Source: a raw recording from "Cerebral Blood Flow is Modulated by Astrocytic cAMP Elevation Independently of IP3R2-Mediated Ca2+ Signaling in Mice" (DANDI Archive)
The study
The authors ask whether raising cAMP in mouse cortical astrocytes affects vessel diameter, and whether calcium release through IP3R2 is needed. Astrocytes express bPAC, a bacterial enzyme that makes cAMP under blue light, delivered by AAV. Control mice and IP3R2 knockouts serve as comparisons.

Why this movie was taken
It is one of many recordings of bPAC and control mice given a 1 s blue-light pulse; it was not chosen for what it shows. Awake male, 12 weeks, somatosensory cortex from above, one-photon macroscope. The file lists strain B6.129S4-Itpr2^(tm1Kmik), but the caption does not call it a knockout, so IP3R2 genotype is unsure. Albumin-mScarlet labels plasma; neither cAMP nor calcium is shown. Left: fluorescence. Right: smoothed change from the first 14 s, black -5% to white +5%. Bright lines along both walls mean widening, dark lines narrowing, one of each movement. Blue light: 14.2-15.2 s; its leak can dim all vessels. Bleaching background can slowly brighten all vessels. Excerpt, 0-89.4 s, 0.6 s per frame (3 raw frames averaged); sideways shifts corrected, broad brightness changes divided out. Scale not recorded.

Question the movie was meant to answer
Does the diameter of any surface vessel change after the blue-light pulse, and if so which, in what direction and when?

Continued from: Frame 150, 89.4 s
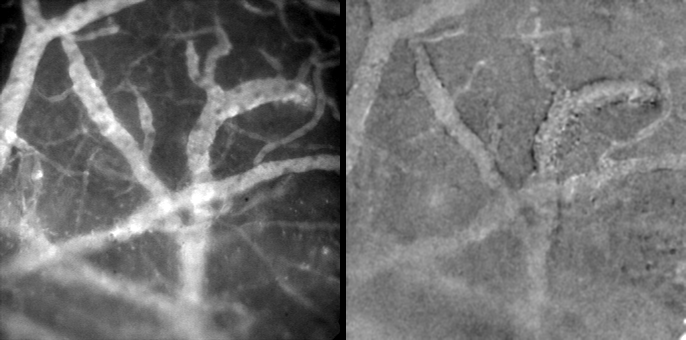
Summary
Arterial smooth muscle sets surface-vessel diameter, while veins mostly follow pressure and flow. Astrocytic cAMP would have to reach that muscle through a relay not visible here. Before light, the right-hand branch, a probable artery, was already about 10% wide at 0.0 s, with smaller excesses in the slender candidate arteriole and left trunk; the branch settled by about 2 s. The pulse coincided with a tissue jolt at 14.4 s, when the arteriole and branch began to widen by about 5%. They peaked at 15.6–16.2 s at 15–20%, the vessel joining the left trunk at 14% and the trunk at 6–9%. The arteriole recovered by 17.4 s, the branch by about 20 s and the trunk by about 22–23 s. Smaller widenings came at about 31, 38, 56–59, 64 and 71 s without light, those at 64 and 71 s with tissue movement. The looping and diagonal veins drifted to about 2–3% narrower from roughly 45–60 s onward. Smooth muscle probably relaxed repeatedly with arousal, movement or vasomotion.

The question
Yes: after light onset, the slender candidate arteriole, right-hand branch, left trunk and the vessel joining it widen, from 14.4–15.0 s with a peak at 15.6–16.2 s, then return within about 3–8 s. This is the largest change in the branch and trunk, about twice the later 64 s episode in the branch. Veins show no clear response; their slow narrowing is uncertain. The cause is not answered. Two control mice of the same dataset also widen their arteries just after the pulse, by roughly 12–14% and 4–7%, and a second recording from this animal shows about 4–6%, matched by a similar widening before its light. Blue light alone can dilate arterioles (PMC5290324), and movement or arousal remains possible, so a brief early dilation does not show astrocytic cAMP at work. No sustained dilation follows, and the role of IP3R2 is untested. Sizes are relative because no scale is given.

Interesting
1. The looping and diagonal veins end about 2–3% narrower while the arteries return to baseline. Lower venous pressure could do this. Confidence is low, because mainly the outer wall of the looping vein moved and a vein in one control mouse drifted similarly; the brighter lumens occur in arteries too and fit bleaching. Two-photon z-stacks with diameter line scans would test it.

2. The slender arteriole recovers before the larger trunk after both 15.0 and 64.8 s, and it peaks slightly earlier after the light. Smaller arterioles may regain tone faster, while larger arteries relax or recoil slowly. Confidence is moderate, from two episodes with movement mixed in. Measuring diameters alongside locomotion, pupil and blood pressure, with smooth muscle calcium imaging, would test it.

3. The dark spots inside the wide vessels keep their places: their pattern is nearly unchanged between the first 14 s and the last 15 s, in arteries as well as veins. They are therefore fixed structures, not passing cells; endothelial or mural nuclei, adherent leukocytes or cells lying over the vessel could do this. Confidence is high that they stay put and low about what they are. Nuclear and leukocyte labels would decide.

